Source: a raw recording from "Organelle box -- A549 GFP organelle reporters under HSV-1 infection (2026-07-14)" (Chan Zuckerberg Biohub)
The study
Live A549 human lung adenocarcinoma cells, each well carrying one GFP-tagged organelle marker, are filmed uninfected or infected with mCherry-tagged herpes simplex virus 1 (MOI 3) on a spinning-disk confocal. The collection allows organelle reporters to be compared with and without infection.

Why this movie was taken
It is one of 18 uninfected control fields for this marker (wells A4, B4); 32 fields are infected (C4, D4). Nobody chose it for what it shows. Four panels show one field: top left, GFP-MAP1LC3B (autophagosome marker), maximum projection that may not span the cells' whole depth; top right, label-free phase, one plane; bottom left, the virus's mCherry channel, one plane, with no virus added here; bottom right, Hoechst (DNA), one plane. There are 7 frames, at 0, 3, 6, 9, 12, 15 and 18 h after virus was added to the infected wells; 0.351 µm per pixel. Cells can move, divide or detach unseen between frames. Fluorescence is reduced in size, with gamma 0.7 and fixed contrast; the brightest parts can saturate. Bleaching, drift and focus are not corrected. Fields of one well may overlap and are not independent replicates.

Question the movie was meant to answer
Without virus, what do the MAP1LC3B signal, the cells and their nuclei look like over 18 h, and does anything change?

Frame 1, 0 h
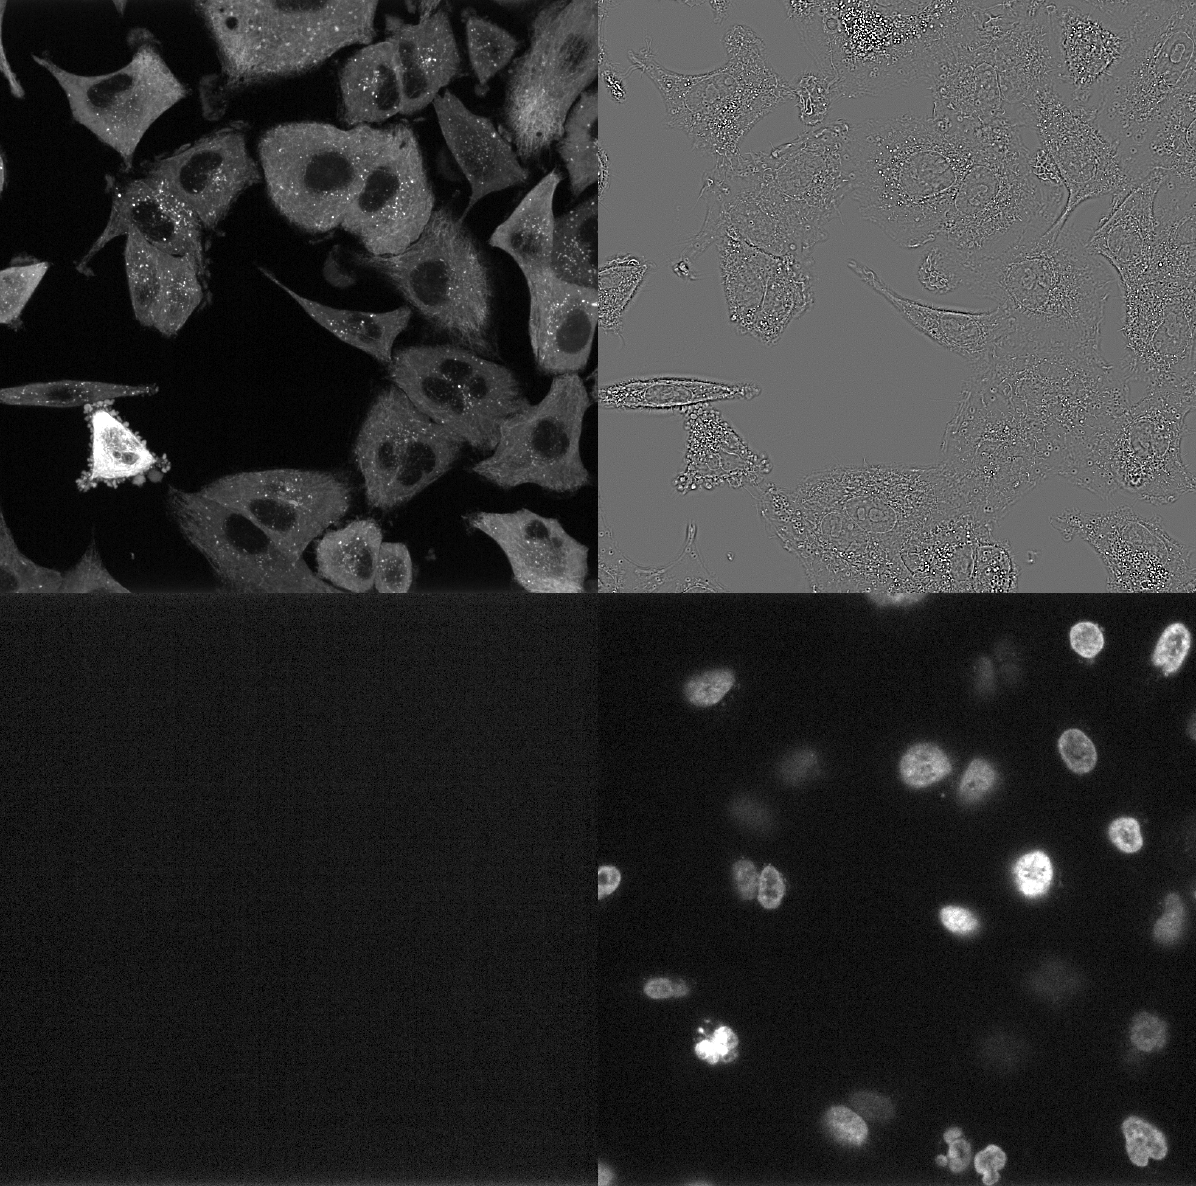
These A549 lung carcinoma cells carry GFP-MAP1LC3B, which reports the membranes of autophagy. LC3 is normally spread through the cytosol. When a cell builds autophagosomes, LC3 is lipidated onto their membranes and gathers into puncta, which disappear as autophagosomes fuse with lysosomes and are degraded. Puncta count therefore reflects the balance of formation and clearance, not flux, and some may be LC3 on other membranes or in aggregates. The infected wells ask how HSV-1 shifts that balance; this uninfected field gives the baseline, and its mCherry channel is blank as expected.

At 0 h most cells are flat, spread and attached, with diffuse LC3 in the cytoplasm, darker nuclei and a variable number of puncta. Some cells have dozens, notably a cluster of neighbours bordering the open space, while others have few, so basal autophagy probably already differs from cell to cell. Most nuclei are smooth and oval, though several are lobed or paired within one cell, probably the nuclear irregularity common in carcinoma lines; the faint ones likely lie out of the single Hoechst plane.

One cell is clearly abnormal without any virus: it is shrunken to about 400 µm² and ringed by blebs, its GFP is intense, and its DNA is bright and lobed with small fragments beside it. Early apoptosis would look like this, but so could a stressed or multinucleate cell, and one frame cannot tell them apart.

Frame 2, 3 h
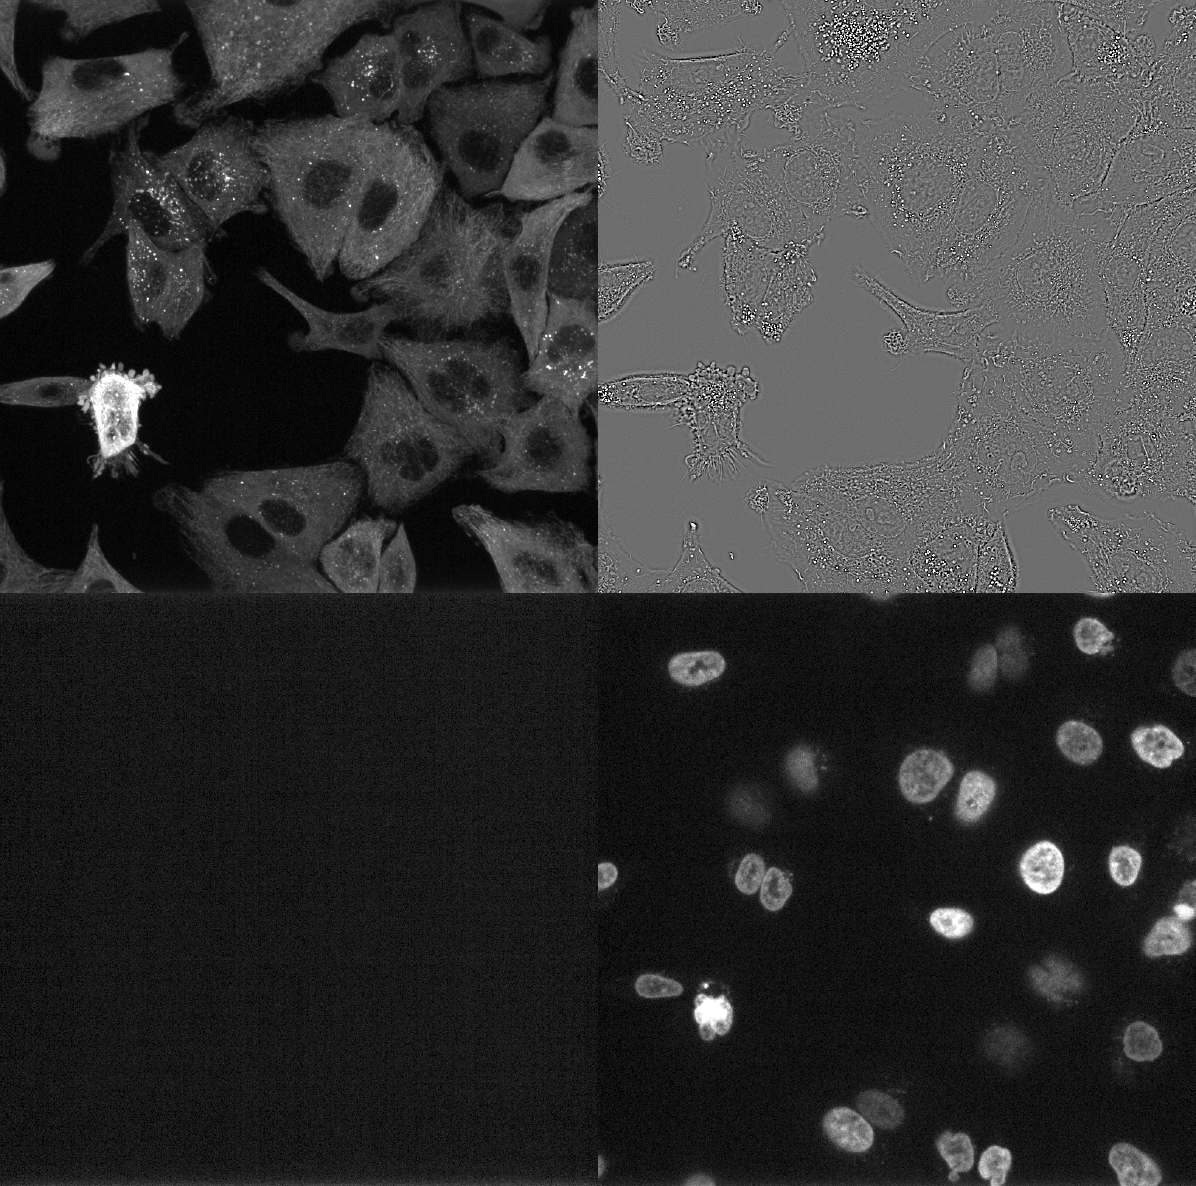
LC3 puncta become fewer across the field, and the loss is uneven. Bright puncta per cell area have fallen by about 40%, and by about 20% when judged against the diffuse GFP, which has itself dimmed by some 15%. Two other uninfected fields fall in the same direction, so the cause is probably shared: clearance outpacing formation as cells recover from handling, helped by cell spreading, bleaching or a focus shift. The slender cell at the open space has lost its brightest puncta, and several broad neighbours show fewer or fainter ones. The cluster of three keeps its many puncta, gathered beside the nucleus in two of them, and a cell at the right edge carries large, bright ones.

Diffuse LC3 looks finely fibrous in spread cells, perhaps reflecting its known association with microtubules. The cells remain motile: the upper-centre pair extends pointed lobes into open space, and a formerly narrow cell has flattened and widened. No mitosis is caught.

The blebbing cell remains attached, GFP-filled and able to change shape, with thin fibres at its base. Its DNA is still bright and lobed, so apoptosis remains possible but is not shown.

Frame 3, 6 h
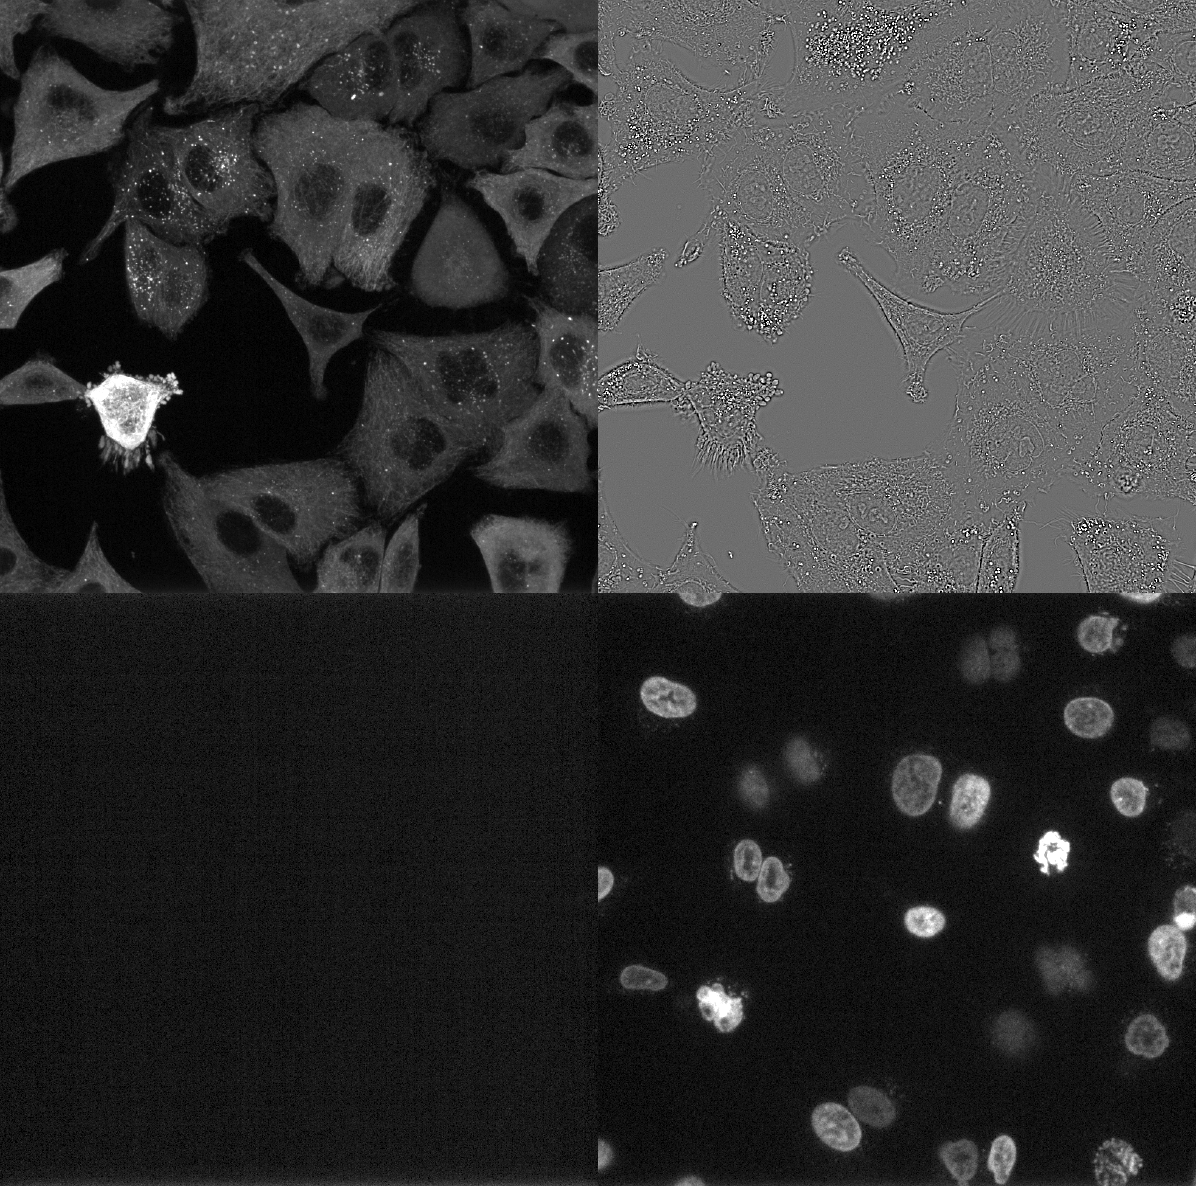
Two cells have entered mitosis, the first divisions caught here. In the cell right of centre, the smooth, bright nucleus seen at 3 h has become a ring of condensed chromosomes, typical of prometaphase. Diffuse GFP-LC3 now fills the former nuclear area, as expected once the nuclear envelope breaks down. The cell has pulled in its margins, leaving radiating retraction fibres, and its fibrous LC3 pattern has gone, probably because interphase microtubules have been rebuilt into a spindle. It shows few puncta, but had few before, so this says little about autophagy in mitosis. A second cell, at the lower right corner, has contracted and its chromatin is speckled, suggesting prophase.

Elsewhere bright puncta per cell area continue to fall, to about half the 0 h level, but unevenly. The cluster of three keeps its puncta, and the right-edge cell keeps its large ones, now spread along one side of the nucleus instead of clumped below it. The slender cell has extended a new process into open space. The blebbing cell remains attached and changes shape, its DNA still bright and lobed, making rapid apoptosis less likely.

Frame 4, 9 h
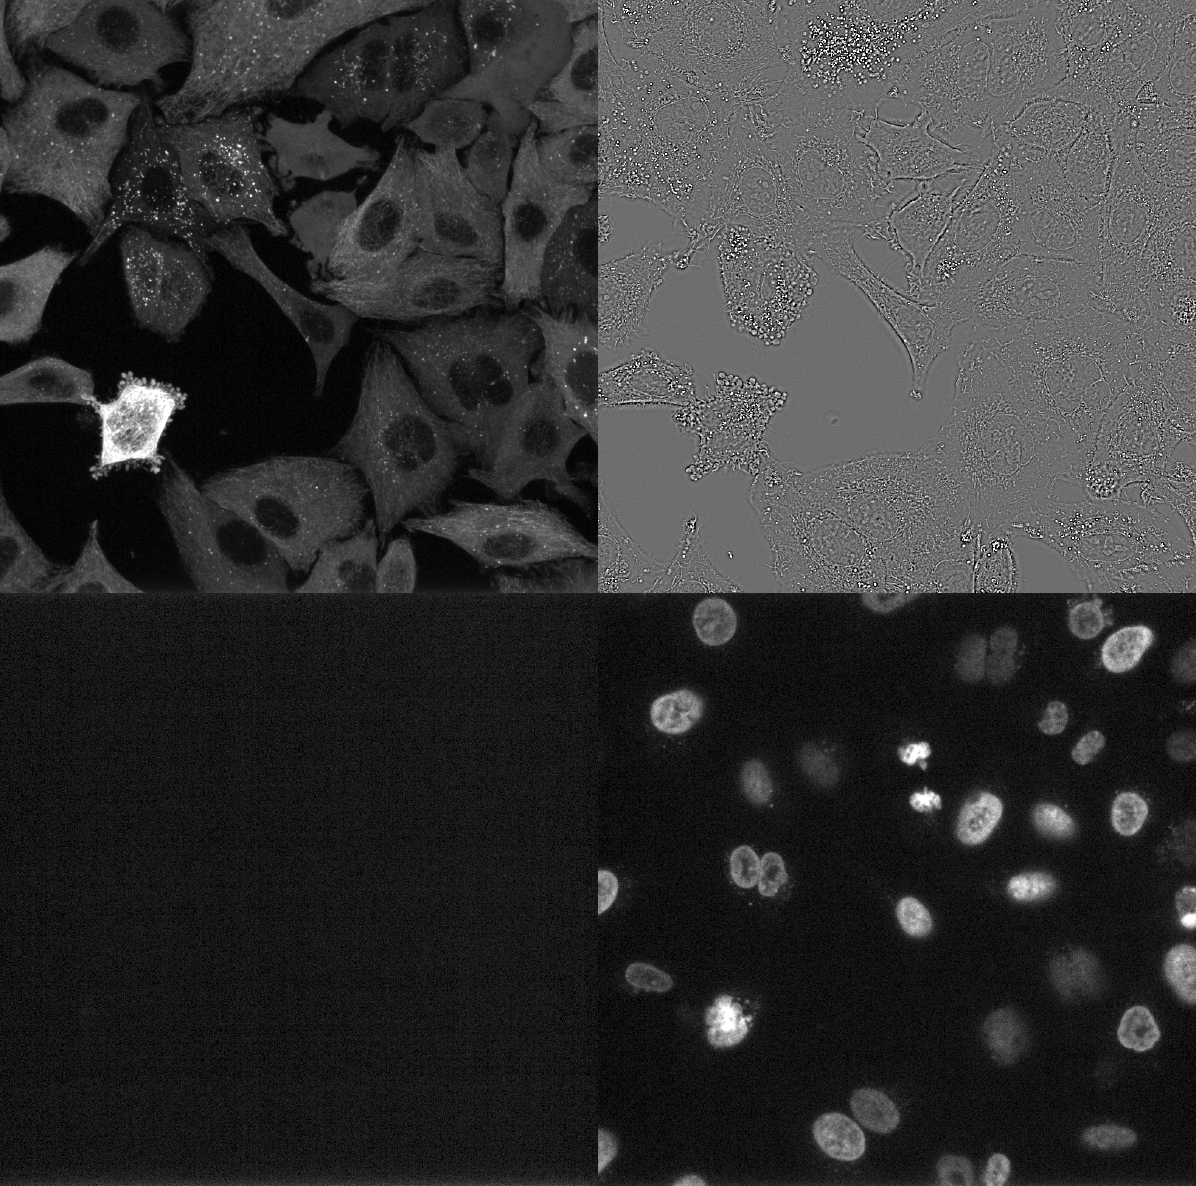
Division is the main event: the prometaphase cell has produced two daughters, and one more cell has probably divided unseen. Where the condensed ring lay at 6 h there are now two smooth nuclei in adjacent spread cells. Both have regained LC3-poor nuclei and, clearest in the lower one, fibrous cytoplasmic LC3, as expected if the envelope re-forms and interphase microtubules regrow. Above them, two small nuclei in compact neighbouring cells have probably replaced the single oval nucleus seen earlier.

The left member of the upper-centre pair is dividing now. Two compact chromatin masses sit in two dim, angular cells that have pulled apart, suggesting telophase with cytokinesis nearly complete. The lower-right cell has re-spread with one smooth nucleus; a sister may lie outside the field, so its division is unproven.

A large cell that has moved in from the upper edge handles the reporter differently. Its LC3 is even, without fibres or clear puncta, and about as bright over its intact interphase nucleus as in the cytoplasm (ratio about 1.1, against 0.4 in an ordinary neighbour). Free EGFP spreads evenly like this in COS-7 cells (PMC2843706), so part of the tag may be cleaved from LC3, though that is a guess.

The cluster of three keeps its puncta while the new daughters show few. The slender cell's process now touches the cluster. The blebbing cell has broadened, its DNA more compact and still bright.

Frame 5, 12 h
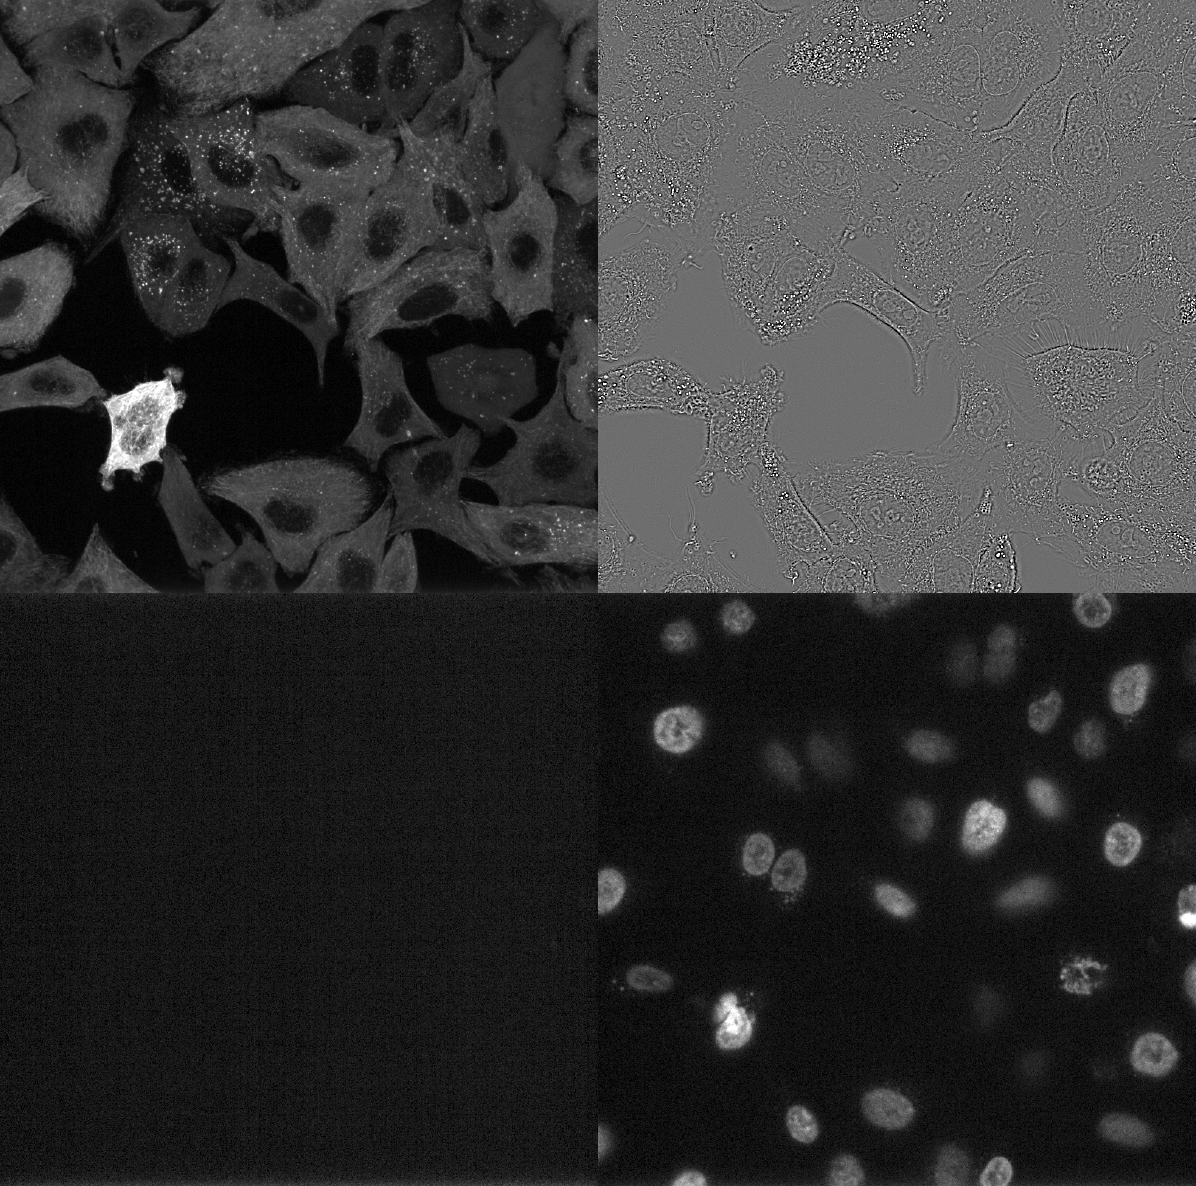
Proliferation continues without virus. The pair in telophase at 9 h has re-entered interphase: their compact chromatin has become two smooth oval nuclei, LC3 is again excluded from them, and both daughters have spread to fill the central gap. Another broad cell to their lower right, whose nucleus was multilobed before, is now in prometaphase. Its chromosomes are condensed and scattered, GFP-LC3 fills the former nuclear area, and its margins have retracted onto fibres, opening space around it. A few puncta remain, so entering mitosis has not removed every LC3-positive structure.

Two more divisions probably went unseen: an upper-left cell and the large triangular cell below centre each appear replaced by two neighbours with smaller nuclei. The upper-left pair still carries two bright LC3 spots facing each other across the narrow cleft between its cells, and a daughter of the triangular cell has one close to its sister. These spots probably flank the midbody, the bundled microtubules of the last bridge between daughters, which supports recent division; they need not be autophagic.

The cluster of three keeps its puncta. Its lowest member has flattened, and its two nuclei, visible by Hoechst throughout, now stand out in LC3 as well, with puncta mainly around one.

The bright cell has lost most of its blebs and stays attached, its DNA now in two dense lobes. It is abnormal, but still not clearly dying.

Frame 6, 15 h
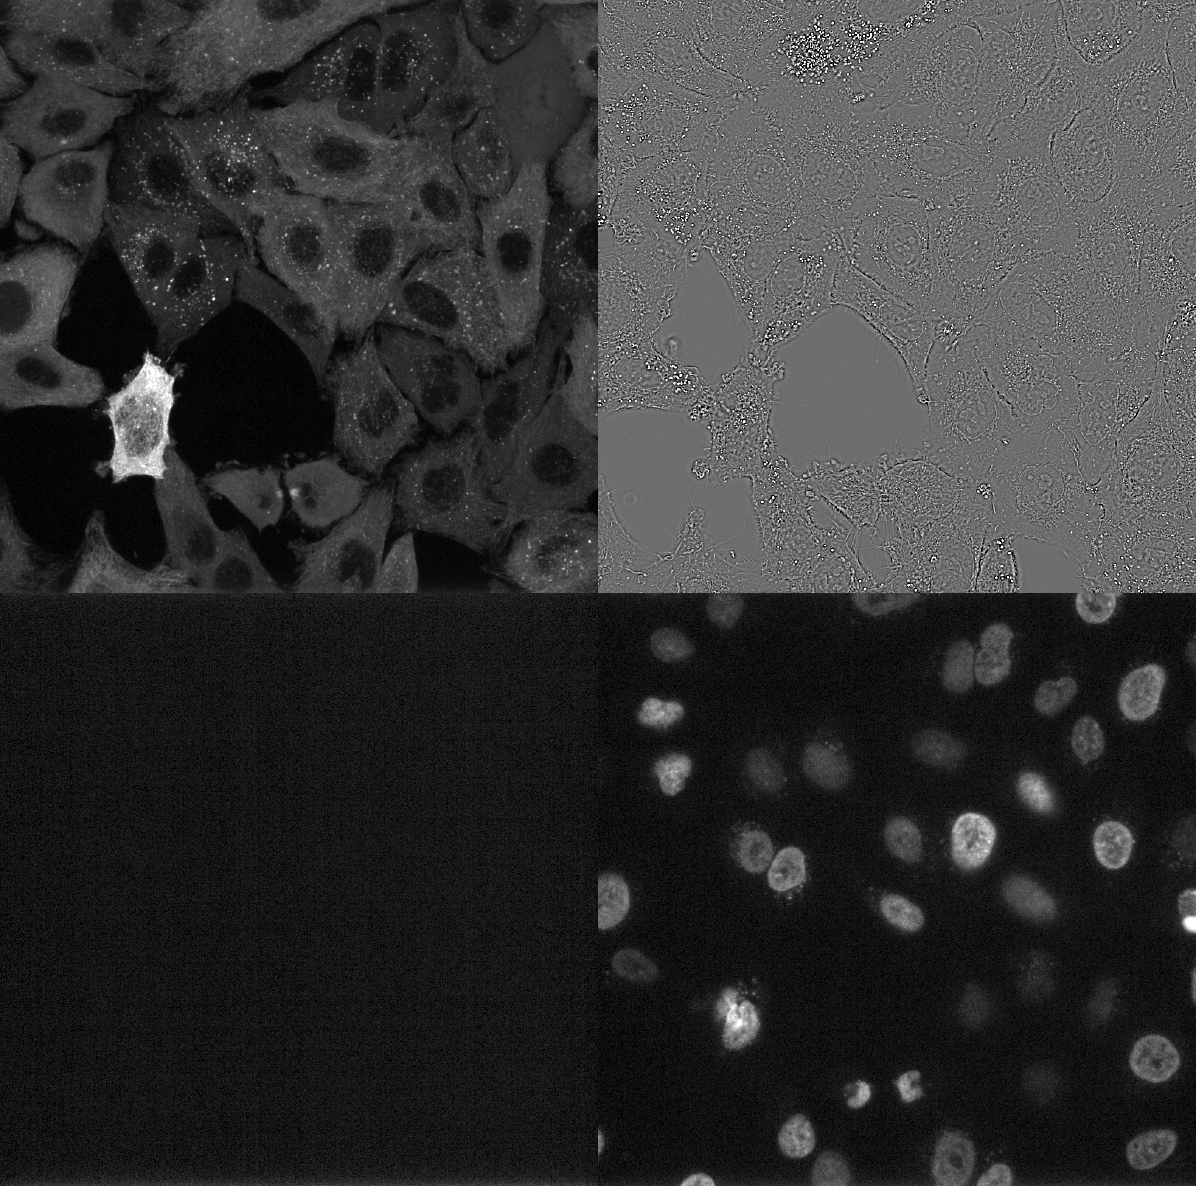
Division continues, with one cell caught finishing and two others probably completed. The broad cell below the open space, in interphase at 12 h, is now two angular cells with small, compact chromatin masses, so mitotic entry and chromosome separation both fit within 3 h. GFP-LC3 is bright in two spots facing each other across the cleft, as in the upper-left pair at 12 h, probably flanking the midbody; the recurrence makes this look like a feature of late division rather than of one cell. The 12 h prometaphase cell has probably finished too: two neighbours with interphase-like nuclear areas occupy its site, one of them lobed. At the upper left, a large cell has been replaced by two smaller ones whose bright, uneven nuclei suggest recent mitosis, and one daughter carries a single bright LC3 spot near the shared border.

The cluster keeps its puncta. In its lowest member they now surround both nuclei, which would fit one binucleate cell redistributing them or two overlapping cells. Several spread cells right of centre show more small puncta than at 12 h, though flattening or focus may contribute.

The slender cell has broadened, its thin tail replaced by a wide, concave margin, and spreading cells have closed gaps on the right. The bright cell remains attached, its DNA still lobed.

